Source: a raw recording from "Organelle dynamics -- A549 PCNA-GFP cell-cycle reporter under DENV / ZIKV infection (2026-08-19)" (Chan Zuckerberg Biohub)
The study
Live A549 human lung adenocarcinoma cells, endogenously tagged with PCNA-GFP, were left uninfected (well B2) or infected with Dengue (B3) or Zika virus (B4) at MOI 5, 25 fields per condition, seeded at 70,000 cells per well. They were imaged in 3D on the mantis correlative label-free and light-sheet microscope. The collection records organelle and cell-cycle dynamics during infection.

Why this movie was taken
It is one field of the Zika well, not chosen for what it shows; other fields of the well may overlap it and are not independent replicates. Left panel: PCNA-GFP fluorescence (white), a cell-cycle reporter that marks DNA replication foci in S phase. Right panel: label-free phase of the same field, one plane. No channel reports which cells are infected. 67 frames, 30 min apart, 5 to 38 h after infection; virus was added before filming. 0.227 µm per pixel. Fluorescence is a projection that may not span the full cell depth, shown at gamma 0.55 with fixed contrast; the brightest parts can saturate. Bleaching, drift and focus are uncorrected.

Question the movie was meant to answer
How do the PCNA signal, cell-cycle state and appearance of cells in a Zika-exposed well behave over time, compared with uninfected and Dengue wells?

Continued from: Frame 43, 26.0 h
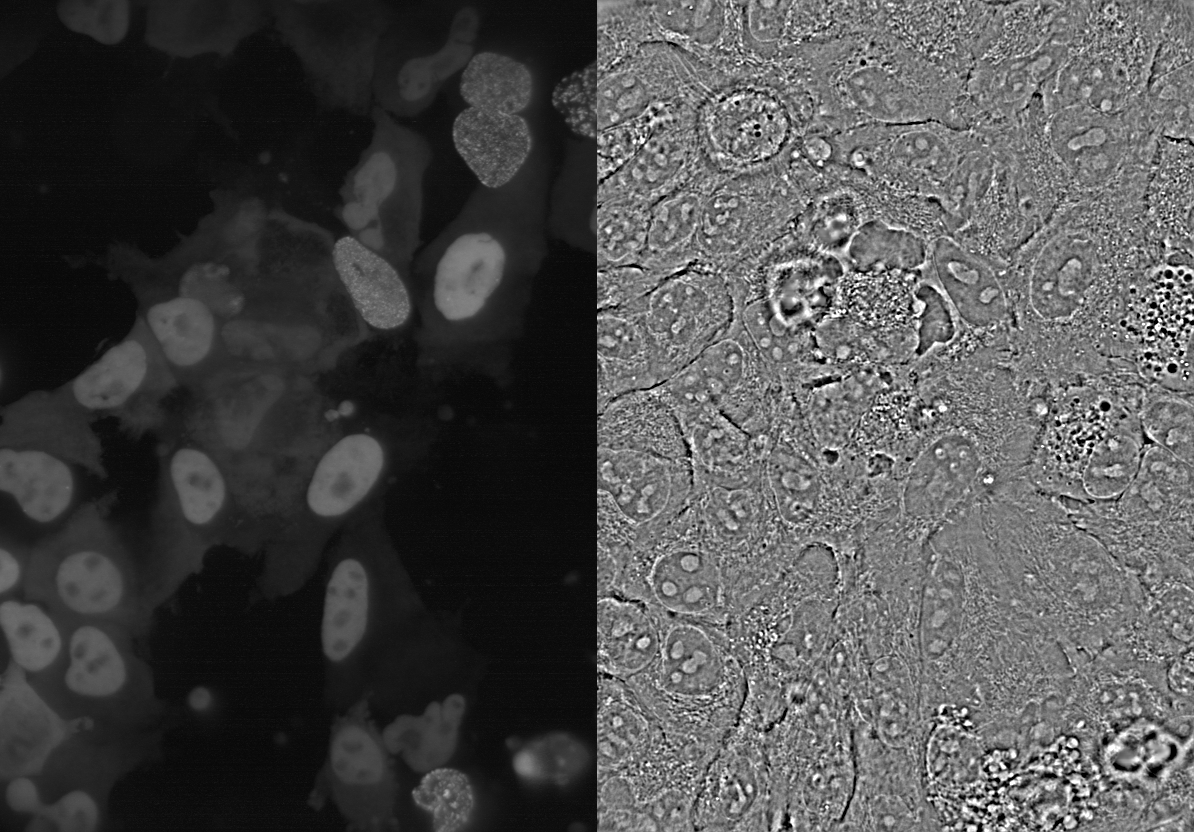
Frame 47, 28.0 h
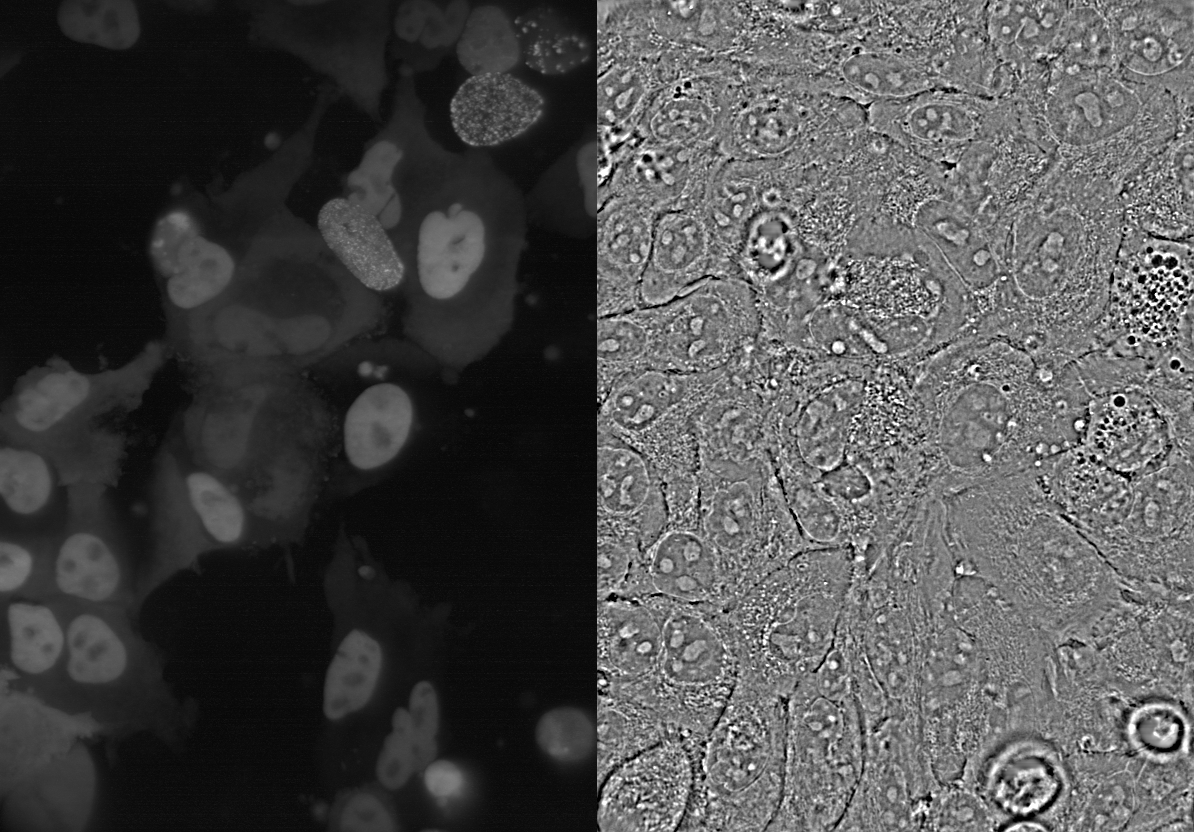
The spaces around the central daughters close, but strong nuclear PCNA does not return. Those bordering the upper cell's granular centre merge by 26.5 h, then close by 28.0 h; a similar space in the lower cell shrinks later. This reversibility argues against terminal vacuolation and fits resealing gaps or transient vacuoles. Dim, elongated nuclei are now clearer, displaced beside granular zones that exclude PCNA. Crowded organelles or, possibly, a viral ER compartment could explain this; reduced PCNA supply or import remains a guess.

The blebbing bottom cell probably dies, condensing into a refractile ball with a bright PCNA body. The apoptotic remnant beside the central cells presses into a neighbour's nucleus, possibly after engulfment.

In the upper-right touching pair, one nucleus becomes diffuse while its partner coarsens, and the edge nucleus shows separate late-S clusters. One of the droplet-filled cells itself rounds at 27.0 h and divides by 27.5 h, and droplets remain in its progeny, so this lipid-like load does not block mitosis. It has no clear PCNA-GFP, another division the reporter misses.

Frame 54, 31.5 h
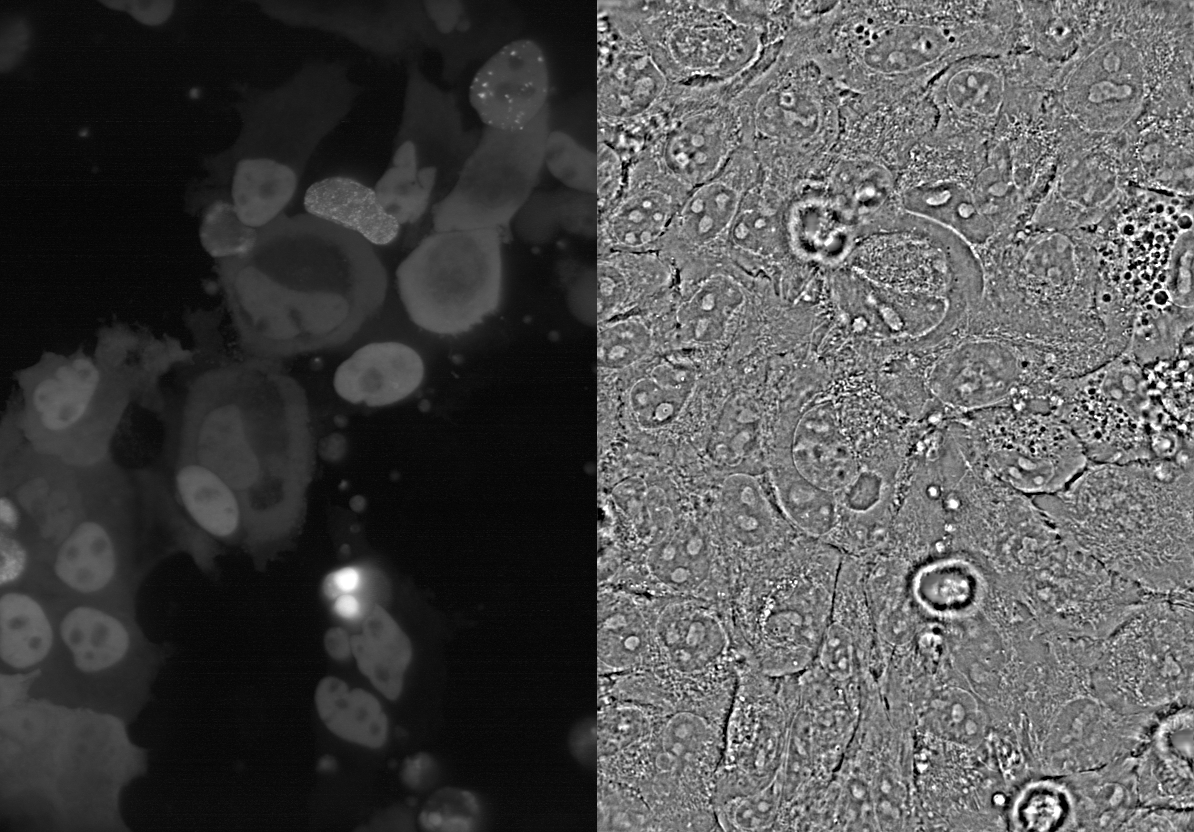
A right-hand cell completes mitosis, but its daughters do not promptly restore nuclear PCNA. It is the touching-pair cell that left S by about 26 h, giving a G2 of about 2.5 to 3 h. PCNA floods the angular cell by 28.5 h as the envelope breaks down, and two ruffled daughters appear at 29.0 h. Both have flattened by 31.5 h, yet the lower one's round nucleus, also seen in phase, stays darker than its cytoplasm, at about 0.6 to 0.8 of its PCNA level. The nucleus has therefore re-formed, and import or retention probably lags; uneven cell thickness could exaggerate the difference.

One cell still enters S: a left-edge nucleus goes from even PCNA at 28.0 h to dense foci by 28.5 h and keeps them to about 31 h. The upper-right nucleus concentrates its foci into large clusters by 31.0 h, then keeps only a few dots, nearly completing S.

The central daughters' PCNA-excluding granular zones sharpen, leaving nuclei compressed and curved alongside. In A549 cells, Zika replication vesicles and modified ER can gather on one side of the nucleus [PMC13288479]. That reading gains support here, but infection remains unproven. The bottom dead cell condenses into two very bright PCNA bodies and shifts across neighbouring cells, suggesting loose attachment.

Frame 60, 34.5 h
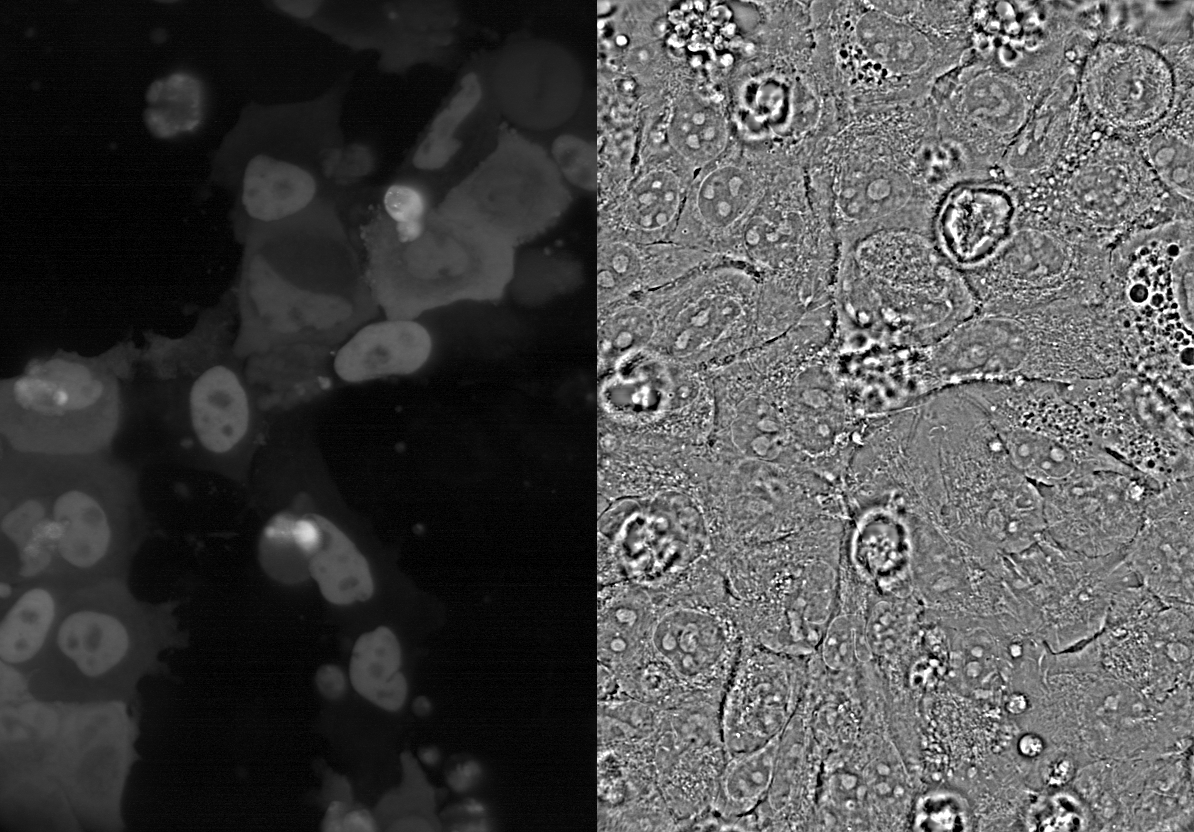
Cell death now outpaces replication. The lower central daughter dies about 13 h after division: its PCNA-excluding zone fills in by 32.0 h, before the cell contracts at 33.0 h and breaks into blebs by 33.5 h, most likely apoptosis. Its sister survives, its nucleus still curved around the granular zone. Loss of that organelle-rich compartment before blebbing fits cytoplasmic collapse, perhaps virus-driven, but infection remains unproven.

The speckled S-phase nucleus near the sister loses its sharp foci by 32.0 h, shrinks by 33.0 h, then its cell blebs and condenses around bright PCNA. Other blebbing cells appear at the left and top, some with little PCNA; the left-edge nucleus that was replicating disappears among bright fragments there, so it may have died too.

The upper-right cell leaves S by 32.0 h and is round at 34.5 h, with a PCNA-excluding bar, probably its metaphase plate, so mitotic entry persists after a G2 of about 2.5 h. No nucleus now shows clear S-phase foci, suggesting reduced S entry, though crowding could contribute. The lower right-hand daughter's nucleus slowly catches up, its PCNA just exceeding the cytoplasm from about 33.5 h, 4.5 h after division; delayed import or retention, not permanent failure, fits best.

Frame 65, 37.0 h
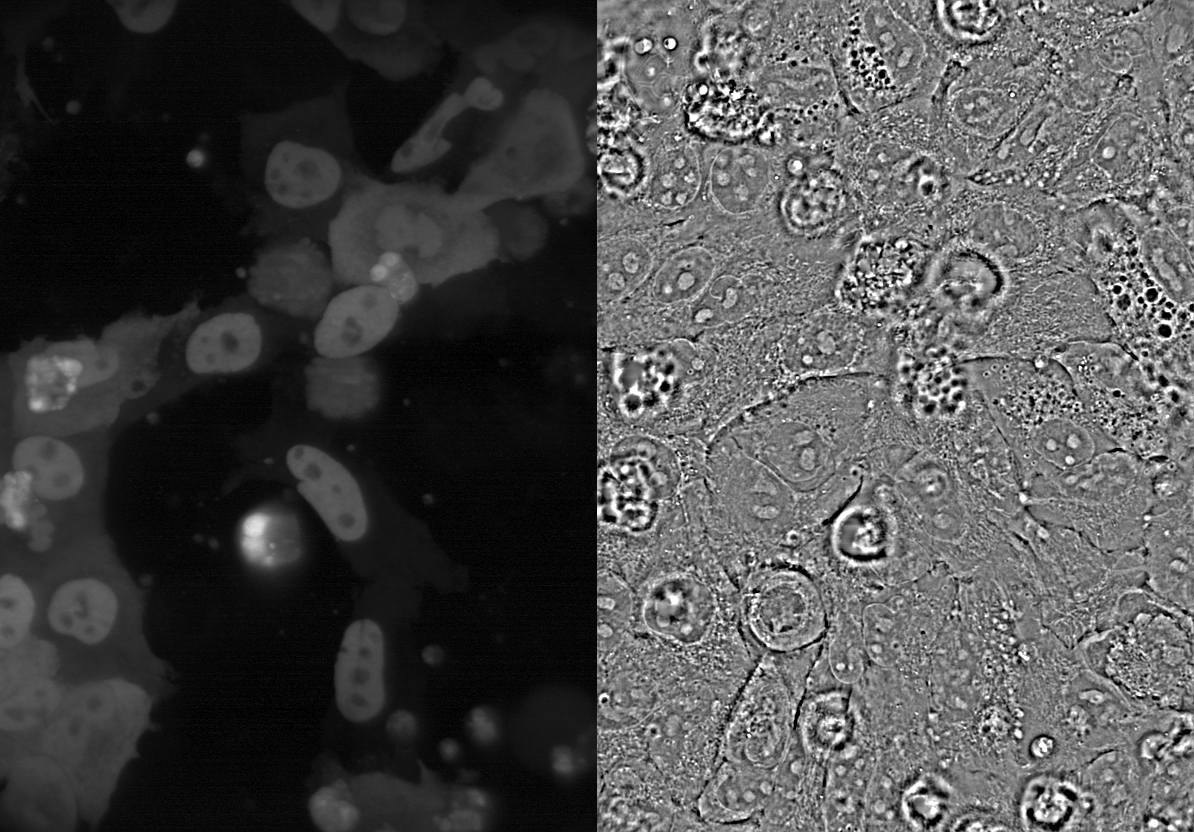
The surviving central daughter now dies about 15 h after division, by a sequence like its sister's. Its PCNA-excluding granular zone partly fills by 35.0 h as the cell pulls in with a beaded edge, the contraction completes at 36.0 h, and by 36.5 h it is a compact cluster of blebs. Both sisters' compartments therefore began to fail before apoptosis-like collapse, which strengthens a shared inherited or viral cause without proving infection. Their remnants hold dim PCNA, unlike the dead S-phase cell's very bright bodies, in keeping with the sisters' poor nuclear PCNA.

Cells without detectable PCNA-GFP also bleb at the upper left and lower left, so death is not confined to reporter-bearing cells. Another such cell rounds by 35.0 h and remains round through 37.0 h with a possible chromosome bar. If mitotic, it is delayed compared with earlier divisions.

The upper-right metaphase cell has divided: two rounded bodies lie side by side at 35.0 h, flatten by 35.5 h, and dim, lobed nuclei reappear by 36.5 h. S entry has not stopped either: a right-edge nucleus with even PCNA at 34.5 h carries coarse foci at 35.0 h and keeps them while phase shows it intact, although such abrupt loading could also be repair. Other intact nuclei keep diffuse PCNA, so S entry looks reduced; quiescence from crowding or stress remains possible.

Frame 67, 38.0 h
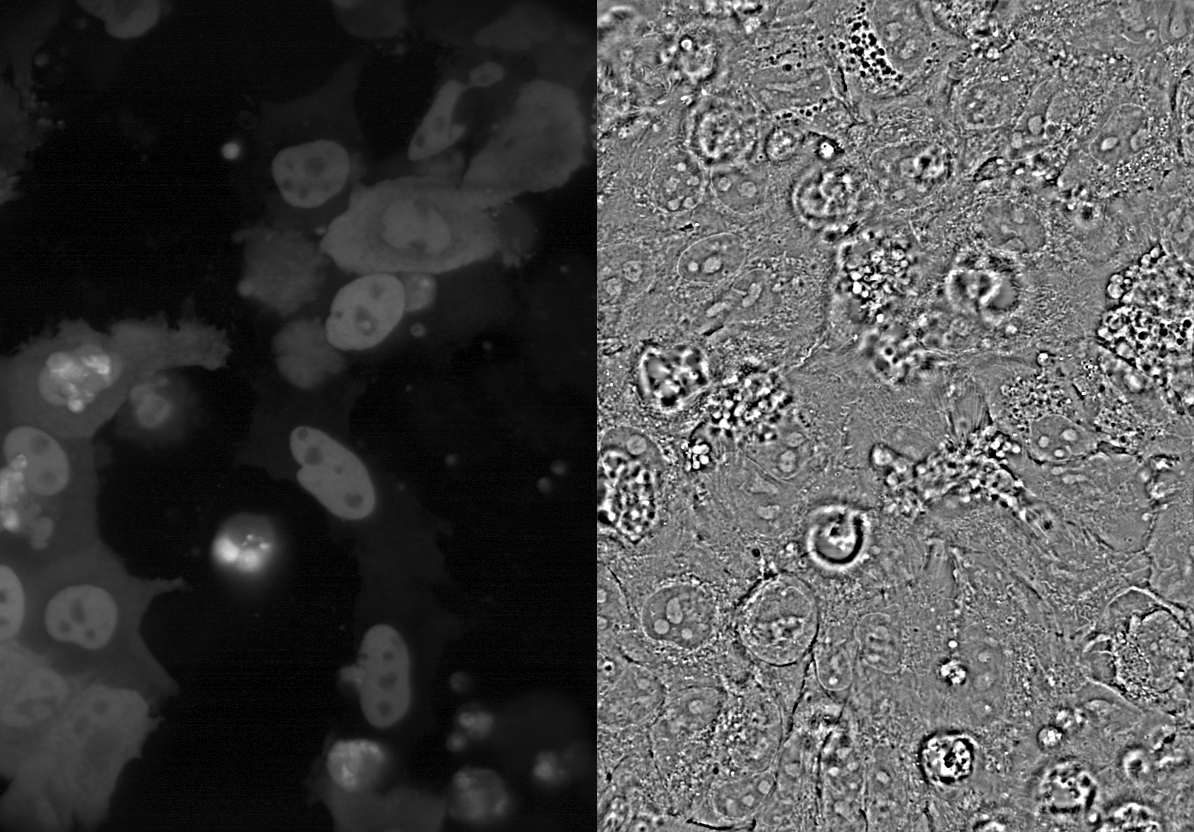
Death again takes a cell that was not replicating. The cell between the left-hand remnant and the centre lay flat at 37.0 h, with an intact nucleus, diffuse PCNA and clear nucleoli. By 37.5 h its nucleus has shrunk, brightened and lost its nucleoli as the body contracts into blebs; by 38.0 h only a dim rounded PCNA body remains in a bubbling cluster. This speed and order fit apoptosis, probably caspase-driven, outside S phase and without the PCNA-excluding zone seen in the central sisters, so neither feature is required for death here.

Two cells without detectable PCNA-GFP also collapse by 38.0 h: the droplet-filled right-hand cell and one beside the notched nucleus, which itself stays intact. The round reporter-negative cell has not divided after about 3 h, so arrest is possible if it is mitotic.

Apart from the focal nucleus slipping out at the right edge, surviving nuclei lack replication foci. Late death with reduced S entry is compatible with Zika damage, but crowding, imaging stress or nutrient loss need testing against the uninfected and Dengue wells.

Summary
PCNA loads onto DNA as clamps at replication forks, then returns to the nucleoplasm, so its pattern tracks each A549 cell's passage through S phase. At 5 h the cells were unsynchronised, with about nine nuclei carrying replication foci. Through about 25 h, cells entered S, gathered their foci into late-S clusters, released PCNA and often divided. Three cells that finished S by 9 h divided by 10.5–12 h. Where traced, G2 lasted about 1–3 h, and one S phase lasted about 12 h.

An early cell had already condensed by 7.5 h. An S-phase cell fragmented at 17–17.5 h, and deaths accumulated after 23.5 h, both in and outside S. The central pair born at 20.5 h never regained strong nuclear PCNA; in a pair born at 29 h, one re-formed nucleus stayed poorer in PCNA than its cytoplasm until about 33.5 h. A metaphase at 34.5 h divided, but only isolated nuclei at the field edges loaded foci after 28 h, at 28.5 and 35 h, while blebbing remnants spread. Condensation, blebbing and nuclear fragmentation suggest apoptosis.

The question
The movie shows active cycling early, continuing replication and division mid-movie, then few S-phase nuclei and widespread death (34.5–38 h). It argues against an early, field-wide S or G2 block, since even slow S-phase cells divided.

Other fields give a limited comparison. By one focus index, the share of intact nuclei with foci fell here from about 0.4 (5–12 h) to 0.25 (18–25 h) and to none fully in view (34.5–38 h); a second field of the Zika well fell to about 0.1. Three uninfected fields ended at about 0.3–0.7. The area of coarse phase texture typical of blebbing cells reached about 8–10% in the Zika fields and 13% in one Dengue field, where about a quarter of the few remaining intact nuclei were focal, but stayed near 1% or less in uninfected fields. Death and replication loss are therefore associated with the virus-exposed wells and are not explained by imaging alone. Infection is unmarked, the uninfected fields are sparser, and each condition is one well, so crowding, nutrients or well differences are not excluded and no rates follow. In another study at low MOI, wild-type A549 cells survived Zika for days [PMC7349056].

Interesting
1. The central sisters kept weak nuclear PCNA, developed granular zones deforming their nuclei, and died about 13 and 15 h after division, each after its zone began to fill. Zika replication vesicles can cluster beside A549 nuclei [PMC13288479]; damage inherited from their large-nucleated mother is an alternative. An uninfected mother that divided near 35.5 h had visibly PCNA-enriched daughter nuclei within about 1.5 h. The sequence is fairly clear; the cause is uncertain. Test with live ER and nuclear-import reporters, then stain for viral envelope protein and dsRNA, alongside more uninfected sister pairs.

2. Late nuclei were intact but mostly lacked foci, suggesting reduced S entry, through quiescence, stress signalling or selective death of cycling cells. Uninfected fields kept replicating. Confidence is moderate for the association, low for mechanism. Test with EdU pulses, p21 and Ki-67 staining and infection staining at matched density.

3. A round cell without detectable PCNA-GFP stayed undivided for about 3 h with a possible chromosome bar, suggesting mitotic delay. Confidence is low. Test with a histone reporter and phospho-H3 staining. Such cells also divided and died, including a droplet-filled one, so reporter-based counts should be checked against all nuclei.

